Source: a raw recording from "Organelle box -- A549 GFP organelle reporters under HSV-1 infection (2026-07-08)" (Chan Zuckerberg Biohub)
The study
Live A549 human lung adenocarcinoma cells, each well carrying one GFP-tagged organelle marker, are left uninfected or given mCherry-tagged herpes simplex virus 1 (HSV-1) at MOI 3 and imaged on a spinning-disk confocal. For this marker there are 32 infected fields (wells B2, C2) and 18 uninfected fields (wells A2, D2).

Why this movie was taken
It is one infected field of a systematic collection pairing organelle reporters with virus signal, and was not chosen for what it shows. Four panels of one field: top left, GFP-tagged TOMM20 (mitochondrial outer membrane), a maximum projection that may not span the cells' whole depth; top right, label-free phase, one plane; bottom left, the virus's mCherry, which fills infected cells, one plane; bottom right, Hoechst (DNA), one plane. Seven frames, at 0, 3, 6, 9, 12, 15 and 18 h after virus addition; 0.351 µm per pixel. Fluorescence is reduced in size, with gamma 0.7 and fixed contrast; the brightest parts can saturate. Bleaching, drift and focus are uncorrected. Cells can move, divide or detach unseen between frames. Fields of one well may overlap and are not independent replicates.

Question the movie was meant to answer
Over 18 h after HSV-1 is added, what, if anything, changes in the mitochondrial marker, virus signal, nuclei and cell shape, and when?

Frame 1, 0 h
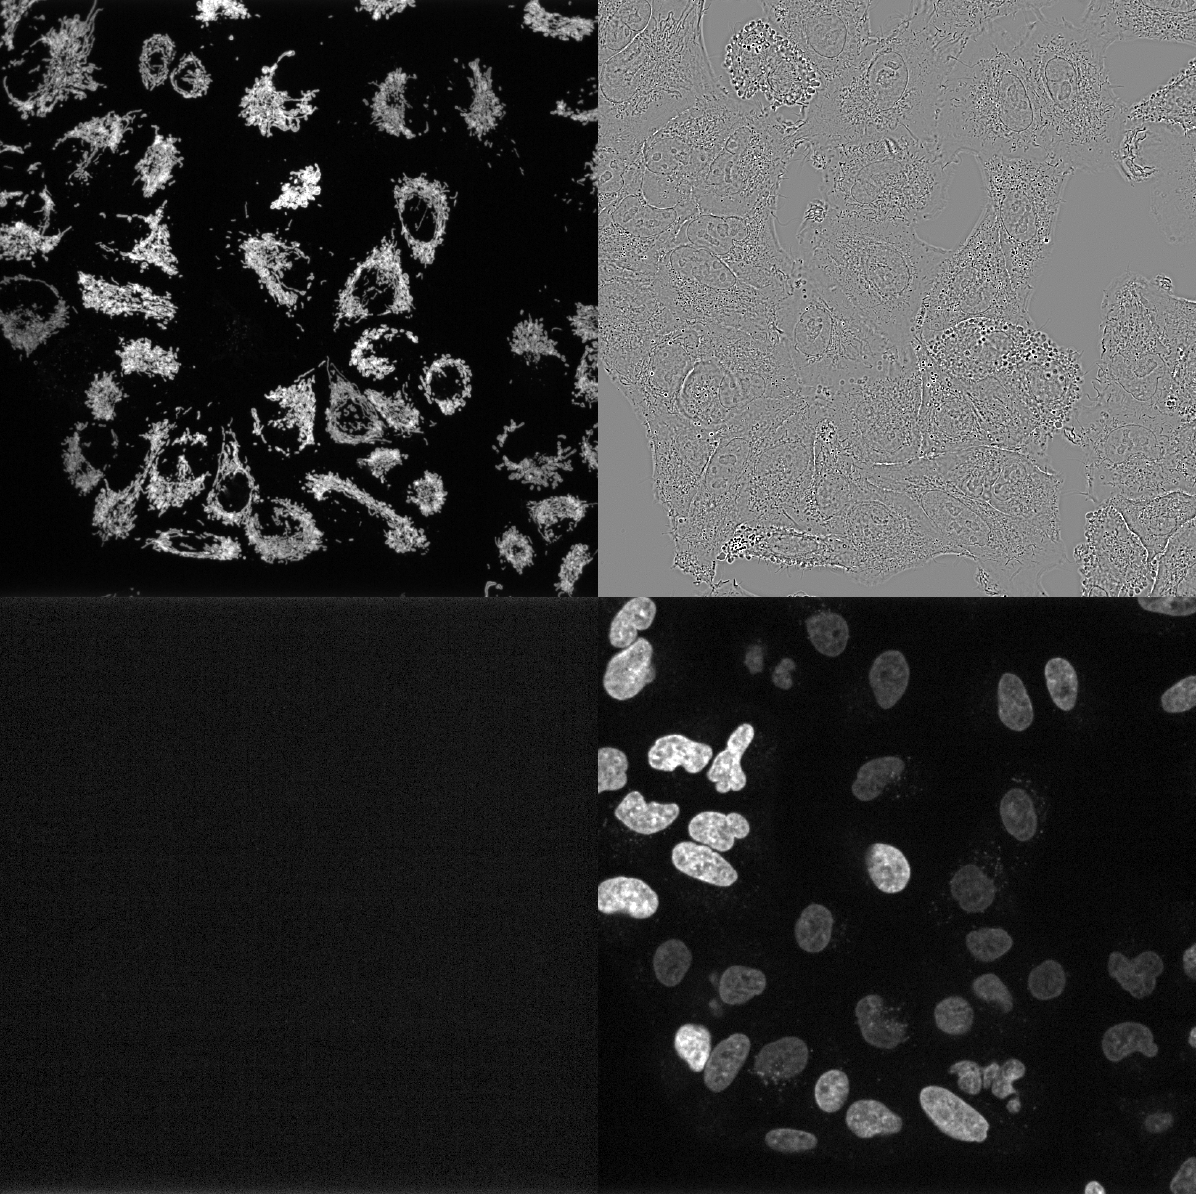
These A549 lung carcinoma cells are still in their pre-expression state: the mCherry panel holds only background, so no cell is yet making detectable viral reporter. TOMM20, part of the outer-membrane complex that imports nuclear-encoded proteins, outlines the mitochondria. Most cells carry dense networks of threads and short rods, packed around or to one side of the nucleus, with a few reaching outward, an arrangement that in other cells depends on microtubules and on balanced fusion and fission. In phase, most cells are flat, spread and in contact, with a few cell-free gaps.

HSV-1 is known to deliver its DNA to the nucleus, express genes in a cascade and build replication compartments that push host chromatin aside. At MOI 3, most cells should receive virus, though not all equally. The experiment asks whether mitochondria, nuclei and adhesion change as the reporter appears.

The population is uneven before any visible infection. A few cells are densely granular or vacuolated, and several nuclei are lobed or in pieces, so these features alone cannot later be blamed on virus. Hoechst is much stronger in one group of neighbouring nuclei, probably from differing dye uptake or efflux, possibly also DNA content. Most nuclei have smooth outlines and chromatin filling their interior.

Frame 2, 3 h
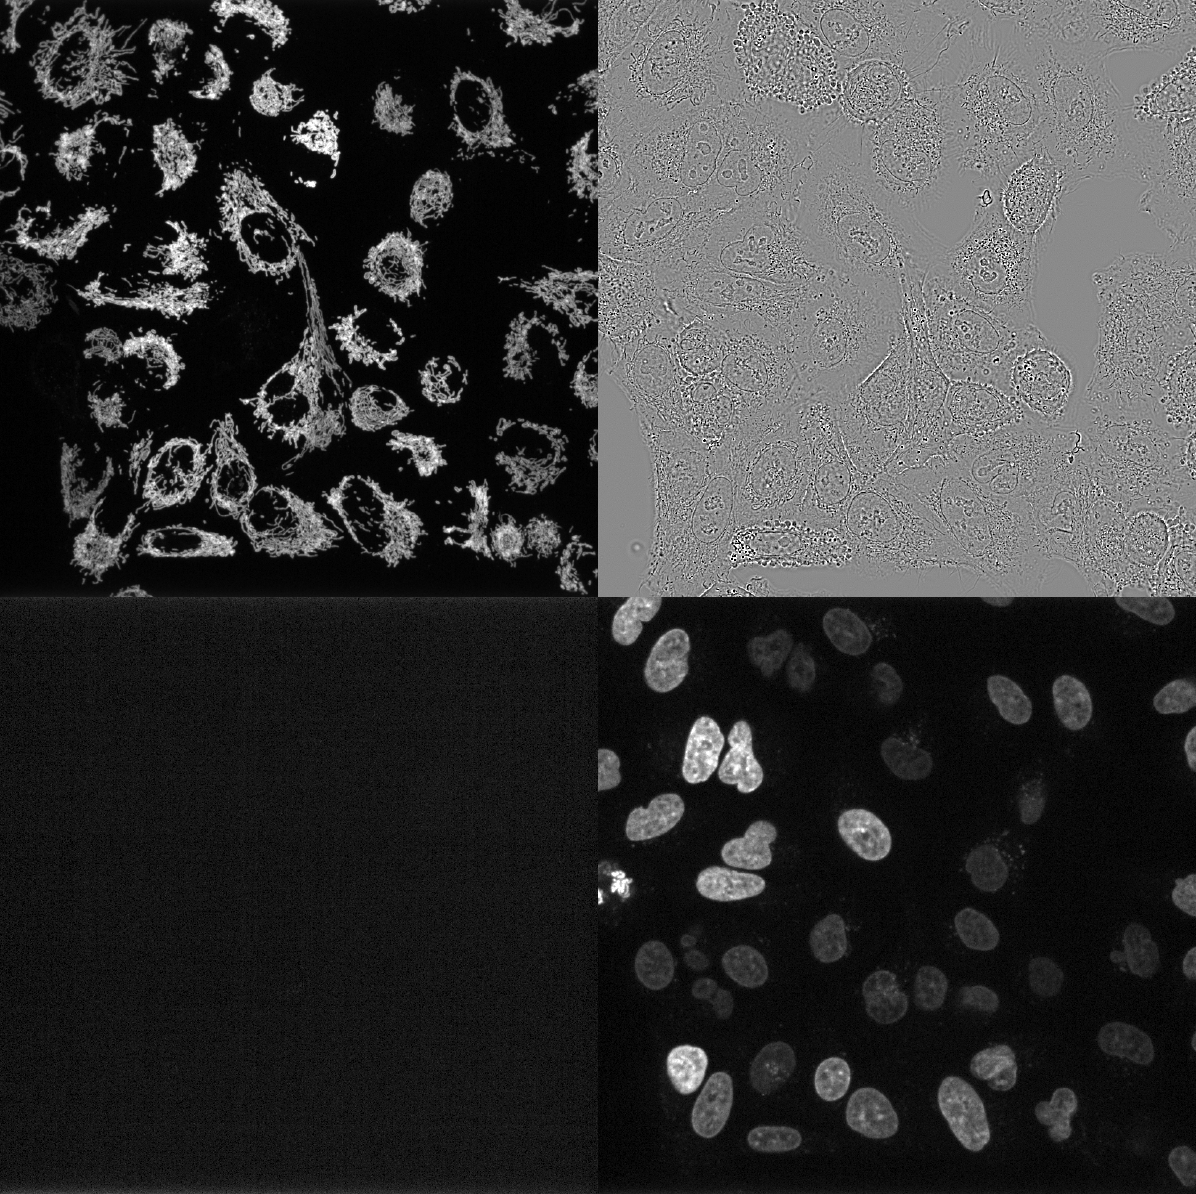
The cells are still without detectable reporter, but their mitochondria are already lengthening. The mCherry panel remains at background; entry and early viral expression could be under way, as known from HSV-1 in other cells, but this reporter cannot show it.

TOMM20 now outlines longer, more separate threads in many cells, where packed short rods dominated at 0 h; connected networks rise on average from about 13 to 16 µm. Two other infected fields lengthen over the same interval and three uninfected fields do not, so a response to infection is likely, with fusion outpacing fission one possible route. Elongated mitochondria were also found at 4 h in other HSV-1-infected cells (PMC11045090). Flatter spreading may contribute.

Near the centre, a cell sends mitochondria in parallel threads along a narrow process toward its neighbour, probably on aligned microtubules. Cells have also covered most of the small central gaps, while a few others have become more compact.

Most nuclei remain smooth, without evident chromatin displacement. One strongly stained nucleus at the left edge has condensed into bright clumps, more likely mitosis than death, though one frame cannot decide.

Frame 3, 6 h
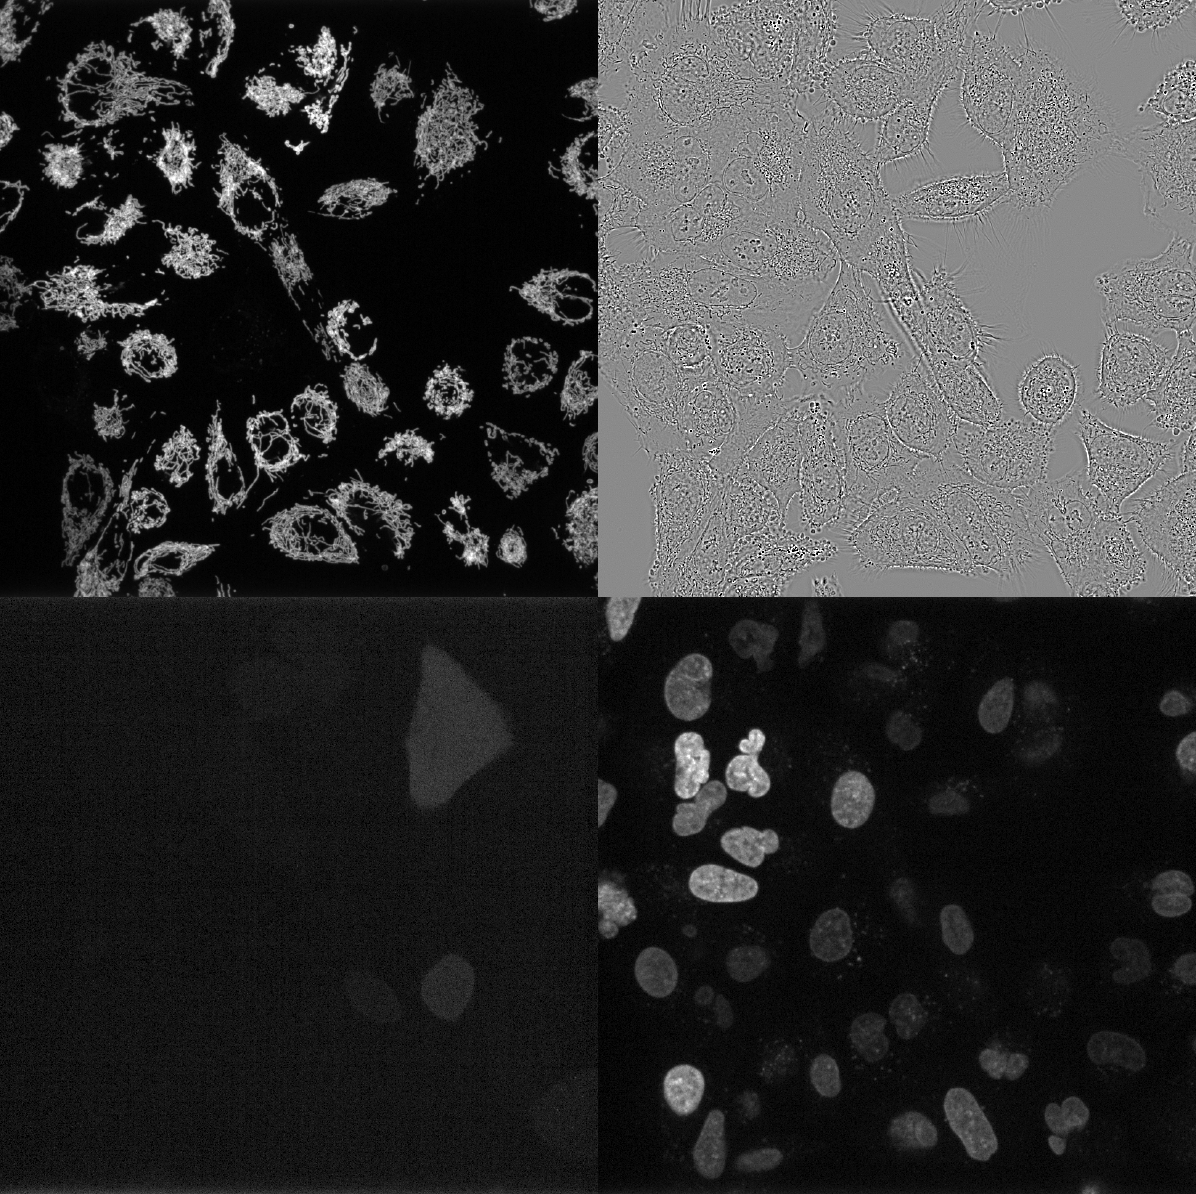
The first cells have now made enough viral reporter to detect, so between 3 and 6 h some infections moved from silent entry into gene expression. mCherry fills a large flat cell at the upper right and a compact round one below it, with fainter signal in a few others. This staggered onset probably reflects different virus doses and cell states; cells still dark may also be infected.

Mitochondria have not collapsed with reporter onset. TOMM20 networks are longer still on average, about 18 µm, while uninfected fields stay near their starting length. A dense thread network fills the large positive cell; the round one has short threads around its nucleus. That round cell was already compact at 3 h, so its shape change preceded detectable reporter.

Several cells have pulled back, widening the gap on the right and leaving fine spikes, probably retraction fibres, including on cells without clear mCherry. Uninfected layers close their gaps over this interval, so early infection is a likelier cause than ordinary motility.

The clumped nucleus at the left edge now looks broader and mottled, favouring mitosis over death. Some nuclei are dimmer, as in uninfected fields, without clear chromatin displacement.

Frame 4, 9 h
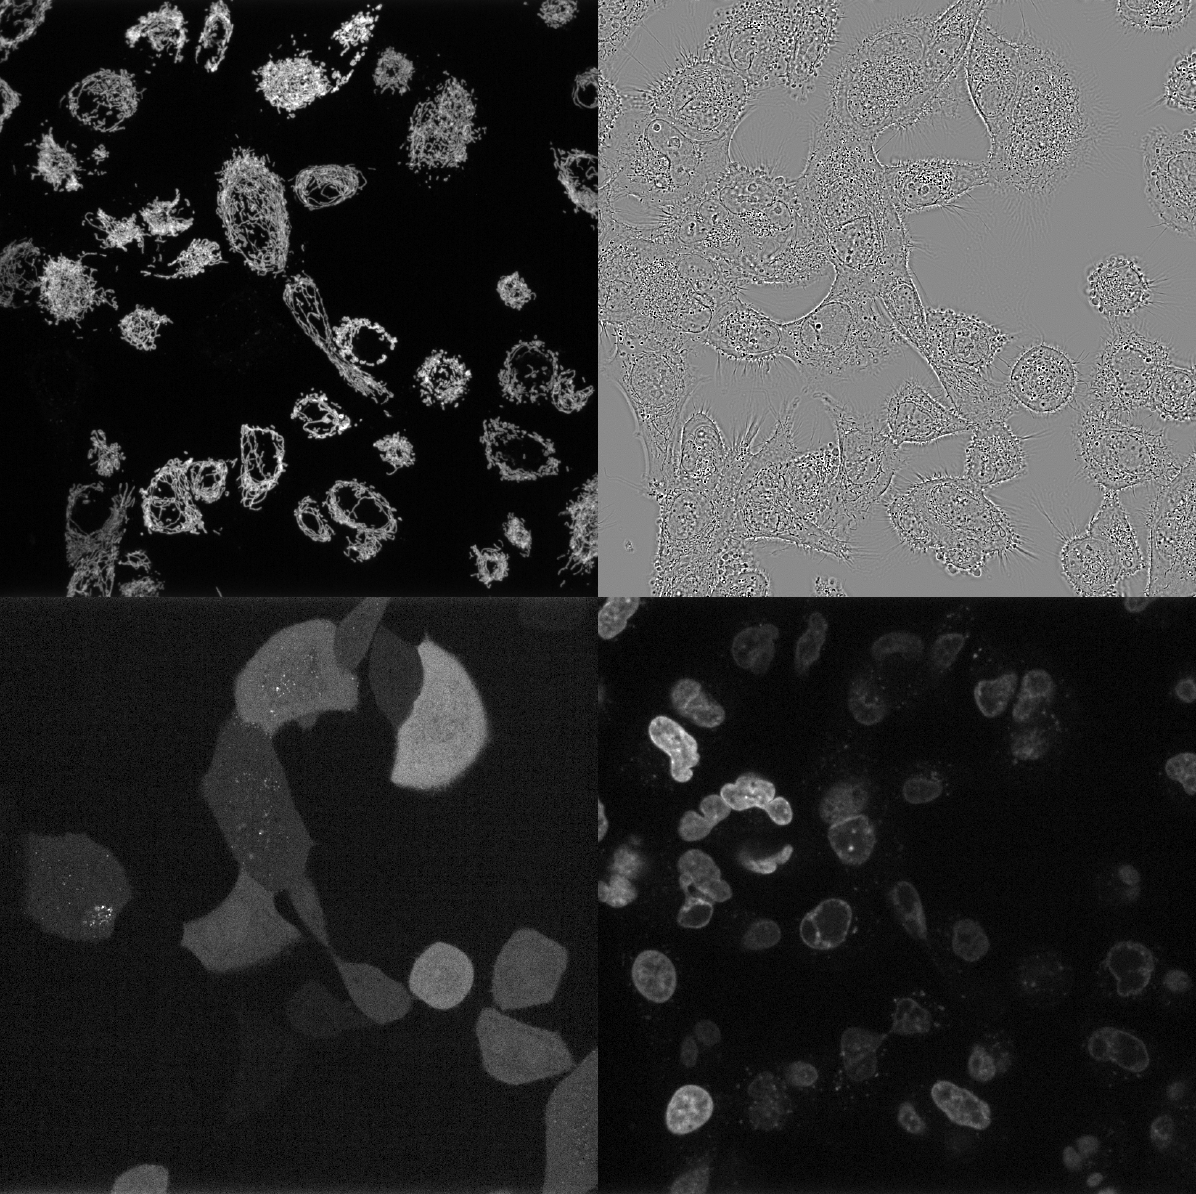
Infection has moved from a few cells to much of the field, and the nuclei of expressing cells are now being reorganised. mCherry is stronger in the two early cells and newly clear in about a dozen others, at uneven levels. Several of these, in the centre and at the right, have lost Hoechst from the nuclear interior and keep a thin bright rim. This fits growing replication compartments pushing host chromatin to the envelope, though no marker here identifies the compartments. Many reporter-dark nuclei still have chromatin throughout.

Mitochondria have not yet shortened overall: connected TOMM20 networks still average about 17 µm, and the brightest cell keeps a dense network. Only the round early expresser is clearly granular.

Cells have retracted sharply: cell-free area rises from about 15 to 25%, while it falls in uninfected fields. Weakening adhesion or greater contractility is likely; some reporter-dark cells retract or bleb too. At the top, neighbours that had separate borders at 6 h now lie within one mCherry outline holding two nuclei, which could mean cell fusion, though a three-hour gap leaves other routes open. Bright mCherry puncta in a few cells may be vesicles or reporter aggregates.

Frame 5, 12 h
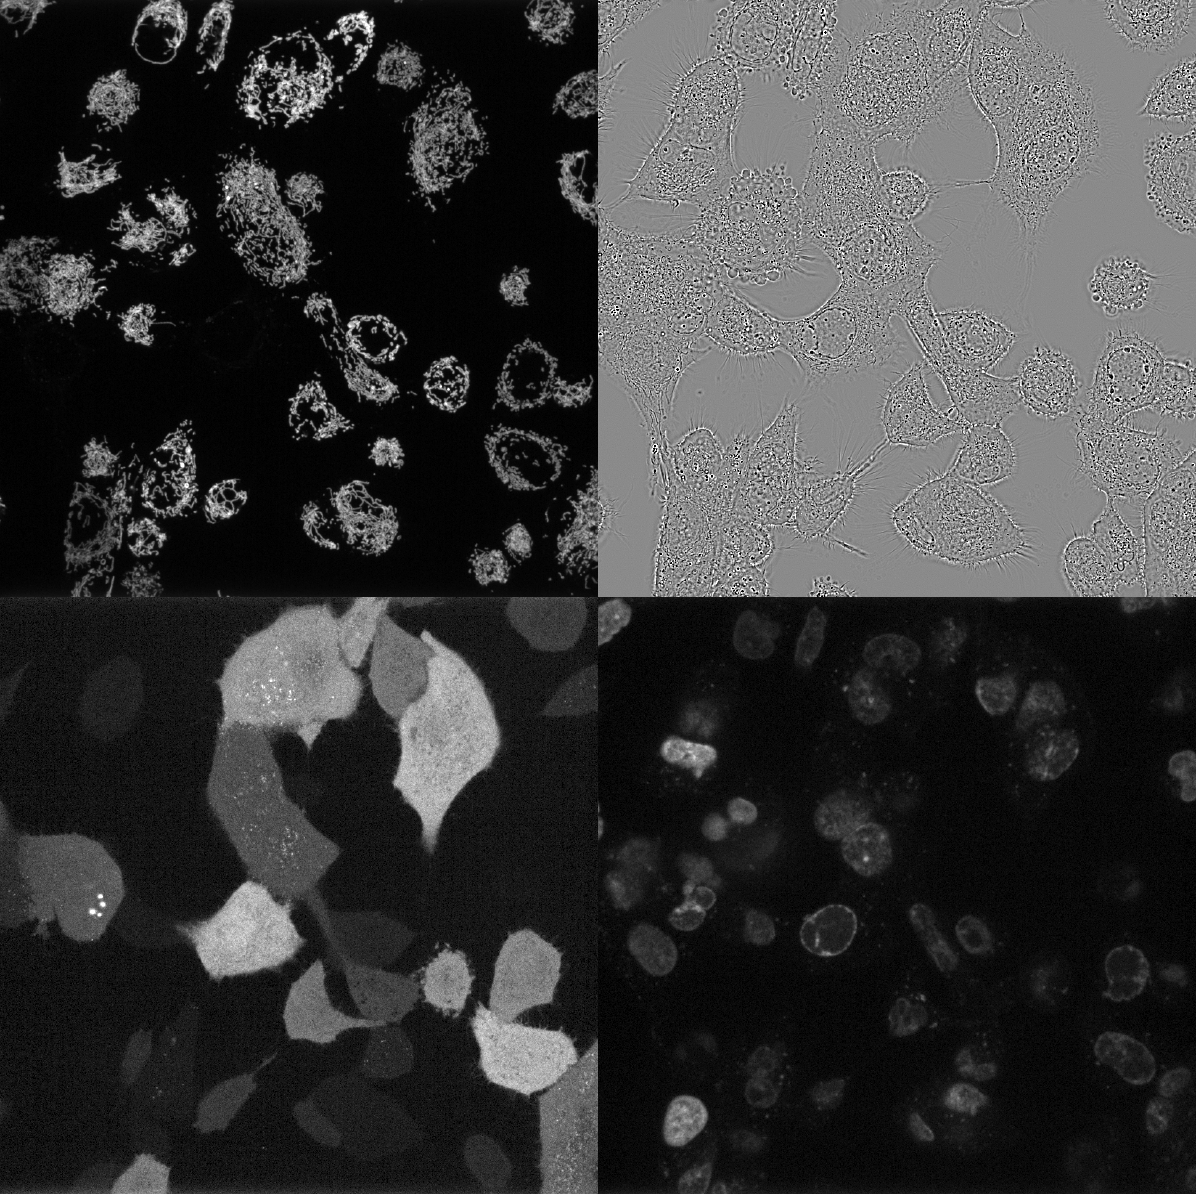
Viral gene expression is now spreading through the population and rising within cells: mCherry appears faintly in many formerly dark cells and strengthens in most positive ones. A central cell and one at the lower right now match the first large expresser, so later onset does not mean weak expression. Puncta in the left positive cell have become a few larger spots, perhaps merged vesicles or aggregates.

This is when mitochondria shorten: connected TOMM20 networks drop from about 17 to 11 µm on average, while uninfected fields hold steady. Threads in the slender central cell and its large neighbour are now shorter and more granular, and the bright upper cell's dense mass has opened into clumps around its nuclei. A barely expressing pair at the bottom keeps long networks, so shortening tends to follow reporter. Fission exceeding fusion is likely, though cell shape contributes.

Rim-like chromatin persists in central and right-hand nuclei. The early round cell has shrunk and roughened, whereas the large early cell has extended a tapered tail, so retraction is not uniform. Reporter-dark cells at the left and right keep the blebs they had at 9 h, and another near the centre has rounded; none can be assigned to virus.

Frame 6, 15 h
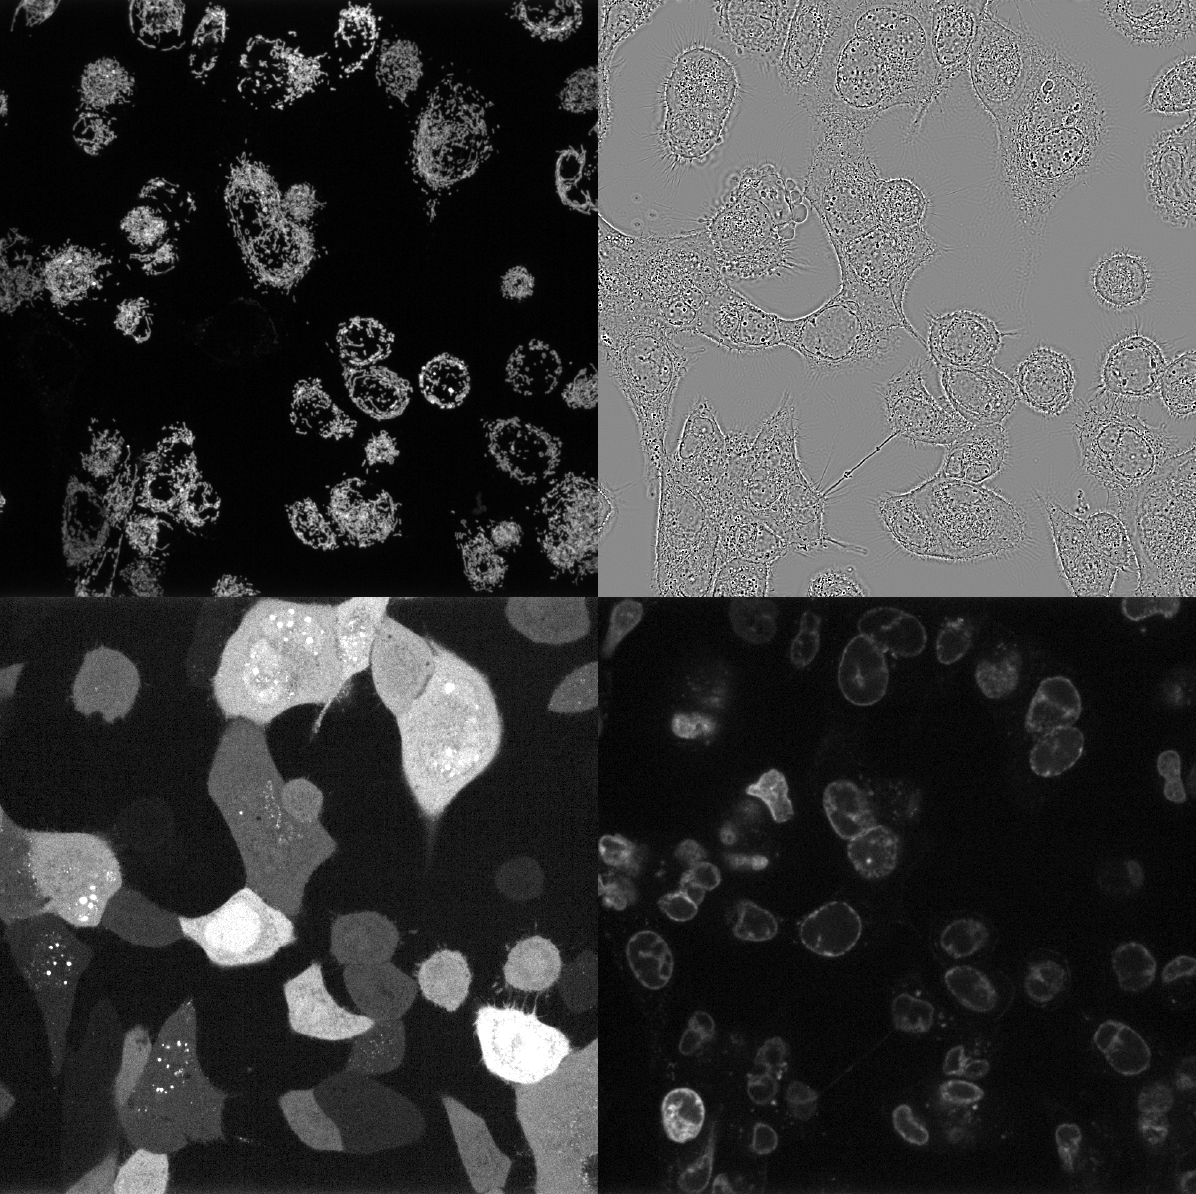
Infection is now dominating the field: about three-quarters of the cell-covered area carries mCherry, and chromatin displacement has spread. Many more nuclei, including both in the large early expresser, have Hoechst-poor interiors and sharp rims, consistent with expanding replication compartments, though better focus probably adds to the contrast. A strongly stained lower-left nucleus in a very weak expresser has joined them, so displacement does not require strong reporter. In the strong central expresser, mCherry now fills the area inside the rim, so reporter is accumulating in the nucleus by an unknown route. Larger mCherry spots appear in several cells, including around the early expresser's nuclei.

Mitochondrial fragmentation has advanced in two expressing neighbours at the right, where TOMM20 networks have become separate dots and clumps. The early expresser still keeps threads, so reporter level alone does not set this response.

The slender central cell has become oval and the right-hand pair has contracted, leaving fibres between them. The central cell that rounded while dark is now mCherry-positive, making earlier infection plausible. The left blebbing cell has larger blebs and a compact, misshapen nucleus, suggesting death, with little reporter. A right-hand cell has lost its blebs, so blebbing alone need not mean death.

